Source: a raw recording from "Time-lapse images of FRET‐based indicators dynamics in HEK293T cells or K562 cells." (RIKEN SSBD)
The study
The authors test FRET-based indicators of binding between clustered protocadherins, cell-surface adhesion proteins, on neighbouring cells. The collection compares original with optimized linkers, and matched with mismatched protocadherin pairs.

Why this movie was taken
It is one of several recordings of the matched γB2-γB2 pair with optimized linkers. Two separately transfected populations of live human HEK293T cells were mixed and imaged 24 h later (Olympus FV1000 confocal, 60x, one plane). One expresses mouse γB2 with the donor mTurquoise2 in EC1, the other γB2 with the acceptor Venus in EC5; both lack the intracellular domain. Both panels show the same 27.6 x 7.2 µm field at a cell-cell contact: top, cyan, donor (405 nm excitation); bottom, yellow, acceptor excited directly at 515 nm (not a FRET channel). 60 frames, about 1.04 s apart, 0 to 61.1 s. Between frames 10 (9.2 s) and 11 (10.3 s) a 515 nm pulse was aimed at a 2.8 µm circle (not drawn), about 72% from left and 52% from top of each panel, to bleach Venus. In this assay, local donor brightening would indicate FRET. Lightly smoothed, 0.046 µm per pixel, fixed contrast, no drift or fading correction; the brightest donor pixels saturate.

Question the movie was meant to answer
Do donor and acceptor signals at the contact change after the bleaching pulse, where, and how do they behave afterwards?

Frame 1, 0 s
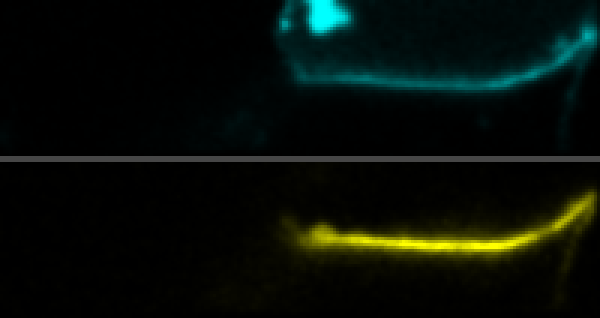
Two HEK293T cells meet along a shared contact, where γB2 protocadherins from each surface can bind across the gap. In structural work on related clustered protocadherins, opposing molecules pair antiparallel through EC1-EC4, while cis contacts near the membrane help assemble these pairs into zipper-like arrays. Matched pairing should therefore bring mTurquoise2 in one cell's EC1 near Venus in its partner's EC5, letting the excited donor pass energy to the acceptor. Bleaching Venus on a short stretch of the contact will remove that energy sink: if FRET is occurring, donor there should brighten. Later Venus recovery would report exchange of molecules. Both proteins lack the intracellular domain, so their accumulation here would not require its signalling or trafficking motifs.

At rest, before the pulse, both proteins line the same continuous contact. Venus is concentrated there, consistent with trapping by trans binding, though co-alignment at this resolution cannot prove it. The donor cell also carries mTurquoise2 on its margin beyond the main contact and in a saturated clump, probably an intracellular pool. Both label a faint membrane branching from one end, possibly another contact. The donor's modest signal along the contact could reflect quenching or simply fewer molecules; the bleach should help separate these.

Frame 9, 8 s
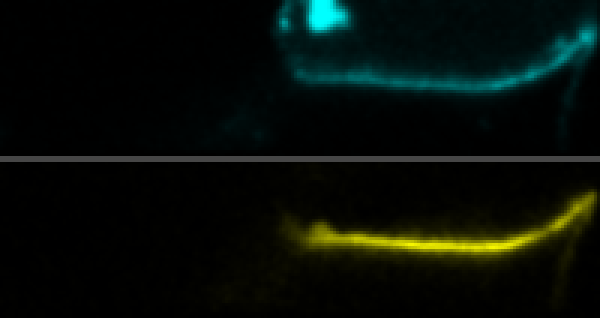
The contact holds steady through the pre-pulse baseline: γB2 on both cells stays along the same line, with no patch forming, dispersing or sliding over 8 s. Unchanged profiles do not mean the molecules are immobile, because γB2 could be diffusing or exchanging between bound and free states while its density stays constant. Only marking a subset, as the coming bleach will do to Venus, can reveal that turnover.

Venus looks slightly dimmer along the contact by 8 s, most likely from gradual bleaching by repeated 515 nm scanning, since no part of the contact is selectively depleted. mTurquoise2 flickers without a clear local rise, so nothing yet indicates that donors are being released from FRET. A real response to the pulse should therefore stand out as an abrupt donor gain confined to the stretch that loses Venus, against this slow drift.

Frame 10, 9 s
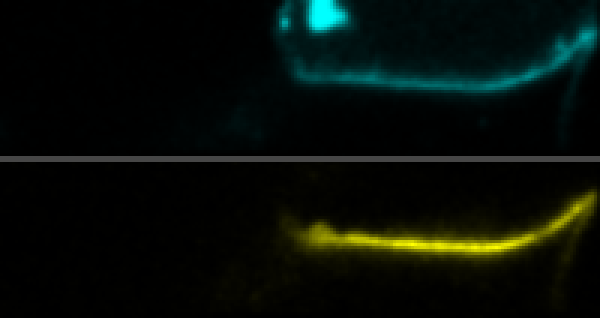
The contact has not visibly changed in this last frame before the pulse. γB2 on both cells keeps the same distribution, and the small differences along the mTurquoise2 line are no larger than its usual frame-to-frame flicker. This is therefore the reference state: whatever binding and exchange are under way, they leave the local density of both proteins steady on this timescale.

The pulse will land on one of the most Venus-rich stretches, where mTurquoise2 is only modest. That pairing would fit donors quenched by nearby acceptors, but uneven donor density explains it equally well. The contact continues on both sides of the target, so the flanks can serve as the comparison for scan-induced fading. They also hold unbleached Venus-γB2 that could diffuse in afterwards, if the molecules are free enough to move.

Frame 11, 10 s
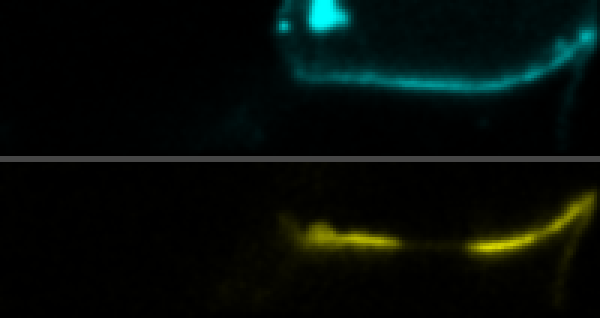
The pulse has destroyed about nine tenths of the Venus fluorescence in the middle of a 3.5 µm stretch of the contact. The γB2 proteins themselves are probably still there, because mTurquoise2 still runs unbroken across the same stretch. With their acceptors gone, the donors facing that gap shine about 45% brighter within a single frame, roughly twenty times the usual flicker. The gain covers nearly the same stretch as the Venus loss, as expected if mTurquoise2 in EC1 had been passing energy to Venus in EC5 of γB2 bound across the gap. If FRET explains all of it, about 30% of the donor output here had been going to Venus, so quenching would account for much of the donor's low signal at this stretch.

The rest of the contact, including the bright spot at its far end, changes by only a few percent, so this is not a general brightening. The remaining doubt is the cause: bleached Venus can sometimes yield a blue-shifted product, and 514 nm light can itself brighten older cyan proteins by 10-15% (PMC3072413; mTurquoise2 was not tested). The gap's edges are still sharp, so little Venus-γB2 has moved in from the flanks within about a second.

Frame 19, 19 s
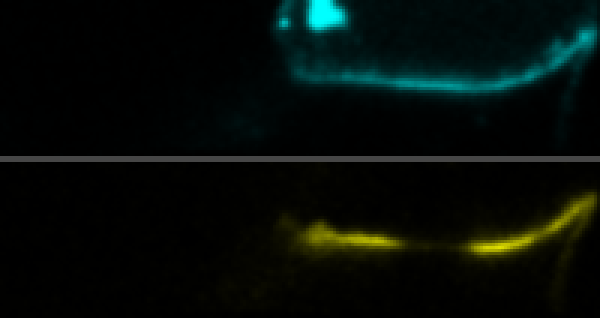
The γB2 molecules at the contact are barely exchanging along the membrane: nine seconds after the pulse, the Venus gap is still about 3.5 µm wide with edges nearly as sharp as at first, and its centre holds only about a tenth of its former Venus. A freely diffusing membrane protein (typically around 0.1 µm²/s) would have blurred those edges by more than a micrometre. Most Venus-γB2 is therefore probably held in place, plausibly by trans pairs tied together through cis contacts. Anchoring through its own intracellular domain is ruled out because that domain is missing. The flanks have dimmed slightly, consistent with scan fading.

The mTurquoise2 gain also persists at about 45-50% in every frame over the same stretch, so it is a lasting step rather than flicker, which strengthens the FRET reading. Persistence does not exclude a blue-shifted Venus photoproduct, which would stay put too. Nor does it show that the donor proteins are immobile: any donor arriving from the flanks would also face bleached Venus and shine unquenched. On the flank nearer the saturated clump, a small mTurquoise2 bump rises about 0.5 µm into the donor cell near 13 s and sinks back within a second or two, so the donor-side membrane or its vesicles are not completely still.

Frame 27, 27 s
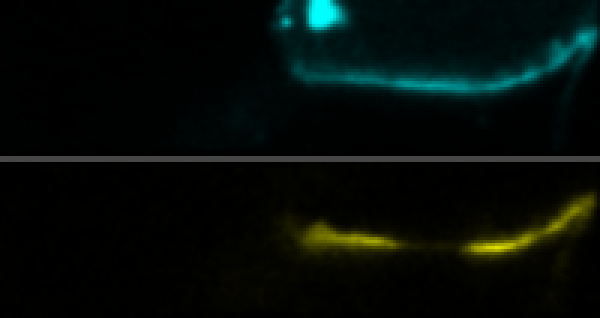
The γB2 contact has stayed essentially locked over these eight seconds. About 17 s after the pulse, the bleached stretch is still about 3.5 µm wide and nearly empty of Venus, with only small edge shifts that come and go between frames. By now, membrane proteins diffusing freely at about 0.1 µm²/s should have blurred both edges by more than the gap's half-width and largely refilled it. The lack of filling therefore strengthens the case that most acceptor-side γB2 is held in the contact, though crowding could contribute.

Venus keeps fading slowly along the flanks, probably from scanning, which could mask a little recovery. The faint side branch is different: it loses mTurquoise2 as well as Venus, while mTurquoise2 on the main contact does not fade, so that membrane is probably also tilting out of the plane. mTurquoise2 opposite the gap holds its raised level without falling back, as expected if those donors remain unquenched while few fluorescent acceptors arrive. The flanks have by now lost about a quarter of their Venus, so any FRET there could be weakening too, yet their donors have brightened by no more than about 3%.

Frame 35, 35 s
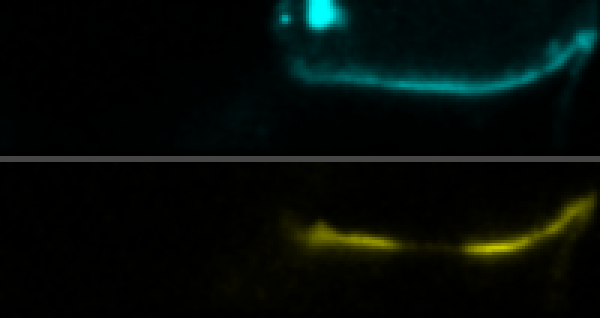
The donor cell seems to be moving a small packet of mTurquoise2-γB2 toward the contact. A bright spot with no Venus counterpart enters the plane inside this cell at 28 s, about 1 µm from the membrane, and barely shifts until 30 s. It then moves close to the contact, dims into a small bulge by 32 s, and is no longer distinct by 34 s. A transport vesicle docking and perhaps fusing would look like this, but so would one slipping out of the plane; no clear lasting local gain confirms delivery. The spot approached the flank beside the gap, so it does not explain the donor gain opposite the bleached stretch.

That gain persists, and about 25 s after the pulse the Venus gap remains nearly empty and as wide as before, while the flanks keep fading. Acceptor-side γB2 therefore remains largely held in place; one vesicle-like event on the donor side says nothing about its turnover.

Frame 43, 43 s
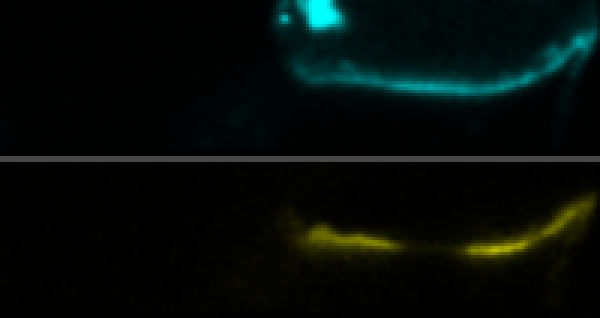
The acceptor-side γB2 still shows no measurable turnover: about 33 s after the pulse, the gap remains roughly 3.5 µm wide and nearly empty of Venus. Even slow diffusion, around 0.01 µm²/s, should by now have spread the edges by some 0.8 µm, yet both have softened by less than 0.1 µm, which puts the effective diffusion below about 0.001 µm²/s. Most of this γB2 is therefore probably kept in place collectively. Individual trans bonds could still open and re-form quickly without letting molecules escape. mTurquoise2 opposite the gap remains about 50% above its pre-pulse level, so the donor has not returned toward its quenched state.

Held together, the two membranes are moving as one: near the gap the contact has bowed about 0.2 µm toward the acceptor cell since the pulse. A faint spot on the acceptor side moves the other way, so simple stage drift does not explain it; a change in cortical tension or pressure might.

Inside the donor cell, another mTurquoise2-γB2 spot appears on the flank nearer the saturated clump: it bulges from the membrane at 36 s, stands about 0.65 µm inside from 37 to 39 s, then blurs into a low bulge that is still there at 43 s. This order does not distinguish delivery from brief budding or a membrane fold.

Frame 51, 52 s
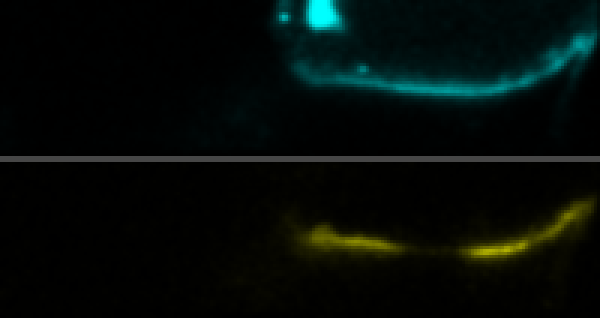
The donor cell still has a mobile mTurquoise2-γB2 structure beside the contact. Over the flank nearer the saturated clump, the low bulge seen at 43 s stays in place until about 47 s, resolves into a compact spot about 0.5 µm inside the membrane, and by 52 s has moved some 0.7 µm along the contact toward the bleached stretch. If it is one structure, it travels slowly, near 0.1 µm/s, as a tethered vesicle or one diffusing in crowded cortex might; an endosome budding off or a moving membrane fold would look similar. With no Venus counterpart, it is probably not a piece of trans-bound contact pulled in with its partner. The earlier merging into a bulge therefore need not have been fusion.

At the contact itself, γB2 remains locked even as the paired membranes keep bowing slowly toward the acceptor cell: about 42 s after the pulse, the Venus gap is still roughly 3.5 µm wide and almost empty. mTurquoise2 opposite it stays about 50% above its pre-pulse level, so the donors show no return of quenching. Neither lateral movement nor insertion has measurably replaced the bleached acceptors.

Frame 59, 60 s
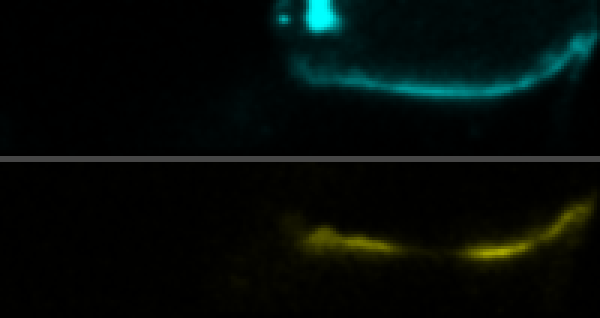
The mobile mTurquoise2-γB2 structure in the donor cell returns to the membrane. It stays compact about 0.45 µm inside until 54 s, closes in by 55 s and joins the contact line as a bulge by 56 s, then broadens and lowers but is still there at 60 s. If this is the structure that emerged from the earlier bulge, it has come back within about half a micrometre of the same place. A vesicle lingering under the membrane or a flexing fold would do this. Fusion is possible, but no clear local donor gain remains to support it.

About 50 s after the pulse, γB2 still shows no measurable acceptor replacement: the Venus gap is about 3.5 µm wide and nearly empty, although the contact there has now bowed some 0.3 µm toward the acceptor cell. mTurquoise2 opposite it remains about 50% above its pre-pulse level, with no selective fall. The lasting local gain supports trans FRET between matched γB2. One point fits less simply: scanning has removed about 40% of the flank Venus, yet donors there are only a few percent brighter. Venus may be in excess, so that the remaining acceptors still quench, or part of the gain may be specific to the pulse. The donor proteins' own mobility remains untested.

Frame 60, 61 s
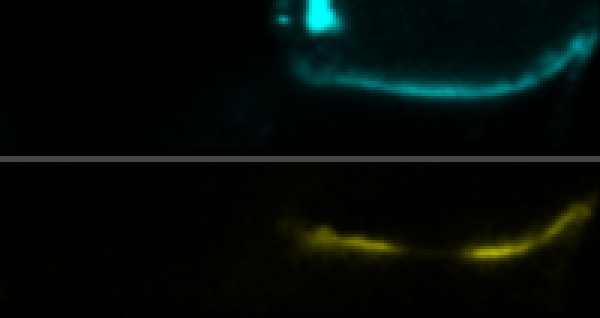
The γB2 contact ends the recording as it has been since the pulse: locked on the acceptor side, with no visible change in the last second. About 51 s after bleaching, the Venus gap is still roughly 3.5 µm wide and nearly empty, while mTurquoise2 runs bright and unbroken across it. Acceptor-side γB2 is therefore probably retained for at least this long, and the donors show no return of quenching. A lattice of trans- and cis-linked γB2 remains an inference, since these images cannot resolve it; electron tomography has shown an ordered zigzag array at HEK293 contacts for the related γB4 lacking its intracellular domain (PMC11830823).

The donor cell's mTurquoise2-γB2 bulge on the flank nearer the saturated clump looks lower than a second ago, leaving a faint bump. Its contents may be spreading into the membrane or leaving the plane, but one final frame cannot separate either from flicker.

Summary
ΓB2 protocadherins from two HEK293T cells line a shared contact, where matched molecules can bind across the gap and bring the donor cell's mTurquoise2 close to the partner's Venus. From 0 to 9.2 s both proteins kept a steady distribution, apart from slow Venus fading. At 10.3 s the pulse had removed about 90% of the Venus from the middle of a 3.5 µm stretch of contact. mTurquoise2 remained continuous there and brightened by about 45% in that one frame, as expected if its donors had lost their energy acceptors.

The Venus gap then stayed nearly empty and equally wide until 61.1 s, while its flanks slowly faded with scanning. Acceptor-side γB2 was therefore probably held in the contact, plausibly by trans pairs linked through cis contacts, although this lattice is not resolved. mTurquoise2 opposite the gap stayed about 50% above its starting level. Meanwhile the donor cell remained active: mTurquoise2-γB2 spots approached or left the membrane at 28–34 s and 36–43 s, and one travelled along it from 47 s and rejoined it near 56 s. From about 20 s the whole contact bowed slowly toward the acceptor cell.

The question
Largely answered for this contact. Between the 9.2 and 10.3 s frames Venus disappears from about 3.5 µm around the target, and it shows no measurable refilling through 61 s. The donor rises about 45% over nearly the same stretch, against about 2% flicker and changes of a few percent elsewhere, and is about 54% above baseline at the end. This supports FRET between γB2 molecules bound across the contact, at an apparent efficiency near 30%. Three other optimized-linker recordings gave gains of about 28–56%, and two original-linker recordings of the same pair, bleached in the same way, gave only about 17–18%; so most of the gain depends on the indicator's design rather than on the pulse alone. It is still not proof: a Venus photoproduct or direct donor photoactivation, 10–15% in older cyan proteins (PMC3072413), could contribute, and no mismatched pair was examined here. Flank donors also brightened only 1–6% although scanning removed about 40% of their Venus, which needs excess acceptor or some pulse-specific effect to explain. Flank fading could hide slight Venus recovery, and donor mobility was not tested.

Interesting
1. Acceptor-side γB2 hardly exchanges for about 51 s despite lacking its intracellular domain; the gap's edges soften by less than 0.1 µm, an effective diffusion below about 0.001 µm²/s. Extracellular assembly could be enough to retain it, and the related γB4 forms an ordered zigzag array at HEK293 contacts when this domain is removed (PMC11830823). I am confident of the slow exchange, less so of the cause. Follow Venus recovery for longer at contacts, on contact-free membrane and in trans- or cis-binding mutants.

2. The donor cell carries mobile mTurquoise2-γB2 structures near the contact, without visible Venus. They could be delivery vesicles, endosomes or membrane folds. The movement is fairly certain, but identity and fusion are not. Image in 3D with membrane and endosome markers, and use a pH-sensitive tag to detect fusion.

3. The contact bows about 0.3 µm toward the acceptor cell near the gap, and its bend becomes rounder. Changing cortical tension or pressure could do this while adhesion persists. Stage drift alone is unlikely, because a spot on the acceptor side and one in the donor cell move the other way, but a focus change may contribute. Track an independent membrane marker in unbleached contacts, with and without myosin inhibition.

